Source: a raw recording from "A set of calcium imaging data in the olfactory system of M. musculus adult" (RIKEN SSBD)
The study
In vivo two-photon GCaMP imaging of sensory neurons, their axon terminals in glomeruli, and mitral/tufted cells, comparing activity during nasal airflow and during odors at several dilutions.

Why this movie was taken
It is one trial in a set pairing guaiacol 1:1000 or acetophenone 1:100 with periodic or continuous airflow. This one is labelled acetophenone 1:100, periodic airflow, one artificial sniff per 0.6 s (odor, dilution and airflow inferred from file labels, airflow also from the series' signals). The signal is from mitral/tufted cells, inferred to be their dendrites in glomeruli; GCaMP variant unrecorded. Both panels show the same 509 x 24 µm strip (0.66 µm per pixel). Top: gray fluorescence, fixed contrast. Bottom: dF/F against the mean of 47-52 s: black no change, red +30%, yellow +80%, white +150% or more, blue -25%, cyan -50%. There are 207 frames, 0.106 s apart (about 6 per sniff), each the mean of 3 scans, covering 47.0-68.8 s of a 76 s recording. Stimulus times are unrecorded; odor onset near 54 s is inferred from other trials of the series. No motion or bleaching correction; the map is blurred (4 µm) and detector offset is not subtracted.

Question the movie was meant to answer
Does mitral/tufted cell calcium vary with the airflow cycle, and does it change around the odor period, where along the strip, when and in which direction?

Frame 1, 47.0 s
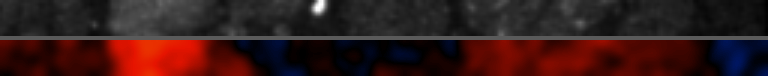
The strip crosses the input layer of the olfactory bulb, where mitral and tufted cells extend apical dendrites into glomeruli. Each glomerulus collects axons from sensory neurons expressing one odorant receptor. Their glutamate depolarizes the dendritic tufts, calcium enters, and GCaMP brightens, while periglomerular and other interneurons can inhibit the same cells. In other work sensory axons in about half of all glomeruli respond to airflow itself, probably mechanically (PMC13116878), so sniffing can drive glomeruli without added odor. The trial asks how acetophenone alters activity already paced by a 0.6 s sniff.

The odor has presumably not arrived, yet calcium is uneven. One territory about 62 µm wide, a plausible single glomerulus with brighter resting fluorescence than its surroundings, stands roughly 30% above its own 47-52 s mean. A broader stretch, probably several glomeruli, is raised by about 10%, while the tissue between them and one end of the strip sit near or slightly below their means. The sharp borders of the active territory argue for local dendritic activity over whole-field movement. This would fit tufts caught near the peak of an airflow-driven cycle, but one frame cannot show rhythm. The compact saturated spot, perhaps a cell body, shows no clear matching rise.

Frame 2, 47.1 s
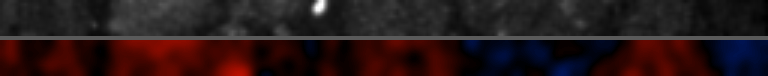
Calcium in the strongest glomerular territory is already falling: its dendritic tufts drop from about 30% above their mean to roughly 10% in a tenth of a second. This would fit a brief sensory input ending, with calcium pumped and buffered away before the next sniff, perhaps helped by interneuron inhibition. The bright spot holds its place, so tissue movement does not explain the fall.

The other territories do not follow together. The broad raised stretch splits: its nearer part slips to just below its mean while its farther part stays about 10% raised, supporting more than one glomerulus there. The tissue just past the saturated spot rises slightly, and the far end stays low. Such differences would suit glomeruli with different sniff phases, but the smaller changes may be flicker. The small bright patch beside the strong territory could be a local process or noise. Two frames, a sixth of a sniff apart, still cannot establish rhythm.

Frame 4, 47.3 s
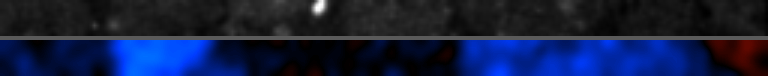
Mitral/tufted tufts in the strongest territory keep losing calcium, passing through their mean to nearly 30% below it by 47.3 s. From about 30% above at the start, that is a steady fall lasting about half a sniff, as expected if airflow drives one calcium pulse per cycle. Because the baseline averages over several sniffs, "below the mean" probably marks a trough between inputs rather than active suppression, though inhibition could help the fall.

Other glomeruli run on different timing. In the broad stretch, the nearer part falls first and the farther part follows about a tenth of a second later, until both sit about 15% low. The middle region peaks slightly above its mean and drifts back to it, while the far end rises from below its mean to slightly above. The bright spot and small puncta hold position, and opposite changes meet at sharp borders, so local activity explains the fall better than movement. A rebound is still needed to show rhythm.

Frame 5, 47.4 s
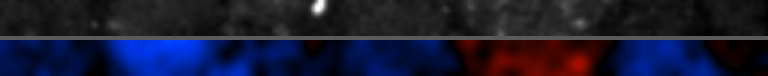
Calcium now surges back into the nearer part of the broad stretch. Tufts across about 90-100 µm, one large glomerulus or two adjacent ones, go from about 17% below their mean to about 10% above it within one frame, and the raw fluorescence brightens with them. So abrupt a rise suits synchronous glutamate release from sensory axons, probably driven by the next airflow pulse. This supplies the missing rebound, though one rebound does not establish a rhythm.

The farther part stays about 12% low, with a sharp border between them. The nearer part fell first and now rises first, strengthening the case for separate glomeruli with different sniff phases. The stationary bright spot and the confined rise argue against movement.

The strongest territory has stopped falling and recovers slightly, to about 20% below its mean, so it may be passing its trough. The middle region slips to about 7% low and the far end drops back to its mean. These could be later phases or interneuron inhibition, but are close to flicker.

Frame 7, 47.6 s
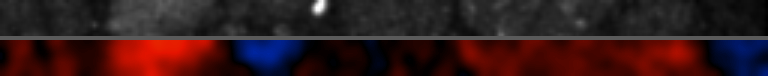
Airflow now appears to recruit the glomeruli in sequence. After the nearer part of the broad stretch, the strongest territory fires: its tufts jump from about 20% below their mean to about 25% above by 47.5 s and hold there at 47.6 s, and raw fluorescence brightens across the glomerulus. A one-frame rise after a fall lasting half a sniff suits synchronous sensory glutamate release followed by slower calcium clearance and GCaMP unbinding.

The farther part climbs through its mean to roughly 15% above it, while the nearer part peaks near 20% at 47.5 s and is already declining. Different receptor sensitivity to airflow, or interneuron inhibition, could set these delays.

Tissue between the strongest territory and the stationary bright spot stays about 10% low, and the far end dips again, so the rise is not field-wide. The pattern broadly resembles that at 47.0 s, one sniff earlier: a first full cycle, though further repeats must confirm the rhythm.

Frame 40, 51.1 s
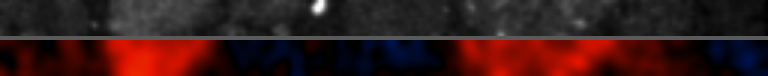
Mitral/tufted tufts still follow the airflow, with the same glomerular order and size of swing after about six sniffs, so the rhythm now looks established before the presumed odor. Between 50.5 and 51.1 s the strongest territory again peaks near 26% above its mean, falls over about 0.3 s to roughly 26% below, then rebounds mostly in one frame; successive cycles repeat at 0.60 s. The nearer part of the broad stretch leads it by about 0.06 s, and the farther part lags slightly. The stable order suggests that sensory input and local inhibition give each glomerulus its own sniff phase. In a companion trial of the same strip with continuous airflow this rhythm is absent, which makes airflow, rather than heartbeat or breathing movement, its likely source.

Weaker glomeruli also cycle. The near end of the strip swings by about 7% either way, slightly after the strongest territory, and the middle glomerulus by a similar amount about 0.1 s after it. The far end moves only 3-4%, in nearly opposite phase, which delayed sensory input or inhibition followed by release could produce. The tissue beside the bright spot is weaker and less regular.

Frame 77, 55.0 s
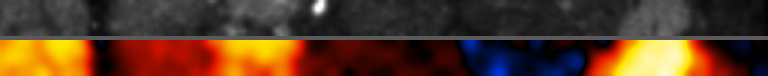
The acetophenone has probably reached the nose, because mitral/tufted tufts now respond far beyond their airflow rhythm. At 54.4 s the tissue sits in an ordinary trough. By 54.5 s the farther part of the broad stretch jumps to about 90% above its mean, and by 54.6-54.7 s it and the territory at the near end of the strip reach the top of the scale near 150%, while the middle glomerulus reaches about 90%. The tissue beside the bright spot follows, peaking near 90% at 54.8-54.9 s. Receptor affinity probably sets much of this order, with the best-matched sensory axons releasing glutamate first.

The formerly strongest territory gains little in peak, about 36% against its usual 28%, but stays above its mean through its usual trough. In a companion trial with continuous airflow the odor briefly lifts this same territory by about 90%, so acetophenone probably excites its sensory input too. The nearer part of the broad stretch rises to about 40% at 54.7 s, close to the time its airflow pulse was due, and is slightly below its mean by 55.0 s. It lags its farther neighbour here because that neighbour fired early, not because its own pulse slipped. Calcium falls quickly in the middle glomerulus but declines smoothly in the farther part, without a sniff-locked dip so far.

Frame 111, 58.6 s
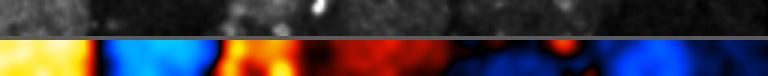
Acetophenone has now split the glomeruli into strongly odor-driven, pulsed ones and steadily suppressed ones. In the near-end, middle and nearer-part territories, mitral/tufted calcium jumps together in one frame at 58.3 s, then declines over several frames. The near end reaches the 150% ceiling and never falls below about 60%; the middle swings from its mean to nearly 90%, and the nearer part from about -15% to +35%. The tissue beside the bright spot lags slightly, while a small, probably somatic spot there stays high throughout. Such pulses at about 0.6 s also appear under continuous airflow in a companion trial, so the odor itself is probably delivered in puffs that help pace them.

The formerly strongest territory crossed below its mean near 55.3 s, lost its airflow pulse over the next few sniffs and now stays about 40% low. The farther part, above 100% at 55.0 s, slid to its mean by about 56 s and is now 20-27% low and almost flat. Interneuron inhibition could silence both, but both are excited by acetophenone at first here or under continuous airflow, so adaptation or depolarization block of strongly driven sensory axons is equally plausible. Bulb imaging elsewhere found mitral/tufted calcium suppression nearly always matched by reduced glutamate input (PMC8059884). In a guaiacol trial the farther part pulses above 140% throughout the odor, so its silence here is odor-specific, not bleaching.

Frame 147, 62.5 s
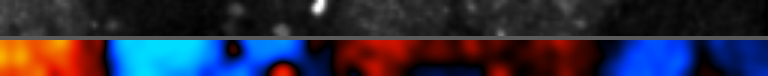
Acetophenone drive ends abruptly in this interval, and the glomeruli do not simply return to their pre-odor state. The last odor-sized pulse comes at 60.2 s. Near-end tufts then fall from about 150% above their mean to 16% by 60.8 s and to their mean by 61.4 s, while the middle glomerulus sinks to about 20% below. This is probably odor offset after some six seconds: odor-sized pulses stop within about 0.2 s of this time in companion trials, including those with continuous airflow. Airflow seems to continue, because the nearer part still makes small pulses at 60.9 and 61.2 s.

The near end and the middle glomerulus miss that first airflow cycle, then fire at 61.7 s to about 58% and 54%, and at 62.3 s to about 80% and 30%, far above their few-percent rhythm before odor. The nearer part follows a tenth of a second later, at about 17% and then 7%. Heightened sensitivity to airflow, rebound from inhibition, or odor lingering in mucus could each produce this.

The tissue beside the bright spot has switched from odor-driven to flat at about 24% low, yet its probable soma stays about 25% raised. The formerly strongest territory sits near -47%, close to the map's -50% limit, so small pulses could be hidden. Loss of its airflow-driven input would lower it this way, with or without lasting interneuron inhibition.

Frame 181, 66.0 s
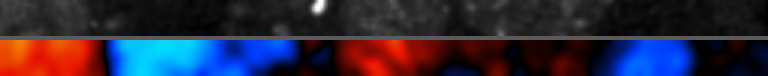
The bulb is still altered about 6 s after probable odor offset: airflow alone now seems to drive large pulses in some glomeruli while others stay shut down. Near-end pulses grew to about 90% above their mean by 62.9-63.5 s and now peak near 75%, falling to about 10% between sniffs. The middle glomerulus recovers from 30% to about 53% and rises with the near end. In a companion acetophenone trial with continuous airflow no such pulses follow offset, so they need the airflow cycle. Lingering odor sampled by each sniff could add to them, but it is not required if these cells have become more excitable.

The near end and middle glomerulus also fire about 0.3 s, half a sniff, away from their pre-odor timing, whereas the nearer part of the broad stretch keeps its original phase and still swings from about -22% to +5%. It is lowest as the middle glomerulus peaks because that neighbour has moved, not because it has. A rebound from inhibition or a response to the other half of the airflow cycle could explain the shift.

The formerly strongest territory stays flat near -46%, and the farther part near -27%, consistent with lasting inhibition or weakened sensory input. The probable soma fades to its mean, so its prolonged response is ending.

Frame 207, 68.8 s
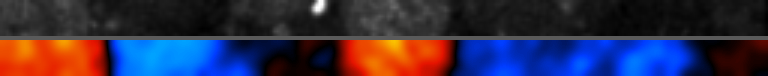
The mitral/tufted cells end the movie still reorganized by acetophenone, although the after-effect is starting to wane in places. Near-end pulses have shrunk from about 75% to 54% above their mean, with troughs near 6%, and the middle glomerulus now swings from just below its mean to about 43-50%. These airflow-locked pulses remain several times larger than before the odor some 8 s after its probable offset, and their slow decline suits a fading change in excitability or the clearing of residual odor from the mucus.

The nearer part of the broad stretch keeps its pre-odor timing and an unchanged swing: it is about 20% low while the middle glomerulus peaks at 68.3 s, reaches roughly +10% at 68.5 s, then sinks as that neighbour recovers. The near-opposite phase persists, but a fixed difference in sensory timing is enough to maintain it; lateral inhibition is not needed.

The tissue beside the bright spot has climbed from about -18% to within 10% of its mean. The formerly strongest territory remains 38-46% low with only a faint cyclic lift, possibly scattered light from its active neighbour because it shares that neighbour's timing, and the farther part stays flat near -28%.

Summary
Olfactory receptor axons release glutamate onto mitral/tufted dendrites in glomeruli, while interneurons shape the response. From 47.0 to 54.4 s, airflow drove a calcium cycle every 0.6 s: the strongest territory swung from about -28% to +28%, the broad stretch pulsed by 14-18% with its nearer part leading, and the near end and middle glomerulus cycled by about 7%. Acetophenone probably arrived near 54.5 s. The near end and farther part reached about 150%, and the middle glomerulus and tissue beside the bright spot about 90-110%. The farther part fell to its mean by 56 s and the formerly strongest territory lost its pulses; by 58.6 s they were about 20-27% and 40% low, while the other glomeruli fired about every 0.6 s.

Odor-sized pulses stopped after 60.2 s, and the near end fell to its mean by 61.4 s, probably odor offset. From 61.7 s the near end and middle glomerulus pulsed with the airflow again, much more strongly than before odor and half a cycle from their old timing. Near-end peaks reached about 90% near 63 s and eased to 54% by 68.3 s. The strongest and farther territories stayed suppressed.

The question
Yes for airflow and for a change around the odor; partial for cause. Calcium varies with the airflow cycle: 47.0, 47.4 and 51.1 s show opposite phases and a repeat, and the rhythm is absent before odor in a companion trial with continuous airflow. It changes clearly from 54.5 s. The near end and middle glomerulus rise, the formerly strongest territory falls lastingly, and the farther part and tissue beside the bright spot rise and then fall. The nearer part pulses more during odor, about 0.1 s late, then regains its old phase. A second acetophenone trial with periodic airflow shows the same pattern. Stimulus times are unrecorded, the odor was probably puffed at about the sniff rate (pulses appear under continuous airflow too), the map's limits hide some peaks and troughs, no blank trial was examined, and inhibition cannot be separated from reduced sensory input.

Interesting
1. After probable odor offset, airflow pulses in the near end and middle glomerulus are about four to five times their pre-odor size and shifted by half a sniff. The replicate repeats this, and no such pulses follow offset under continuous airflow. An inhibitory pause followed by heightened airflow sensitivity, or residual odor sampled by each sniff, could explain it. The pattern is clear, the cause uncertain. Test: record odor concentration at the nose and image sensory terminals.

2. The glomerulus most responsive to airflow becomes the most suppressed by acetophenone, and stays so about 8 s past probable offset. Under continuous airflow the odor first excites it to about 90%, then leaves it about 20% low, recovering by about 67 s; with guaiacol it keeps pulsing during the odor. Adaptation or block of its sensory axons is as likely as lasting interneuron inhibition, and other work found reduced glutamate input behind most such suppression (PMC8059884). I am confident of the decrease, not of its cause. Test: compare sensory terminals with mitral/tufted dendrites, then block GABA receptors locally.

3. The nearer part ends in near-opposite phase to the middle glomerulus (68.3-68.5 s), yet it has its pre-odor timing; its neighbour is the one that moved. An odor's after-effect could therefore change relative sniff phase between glomeruli long after the odor stops. Confidence is fairly high for the shift, low for the mechanism. Test: repeat across dilutions with airflow recorded, and silence the middle glomerulus.

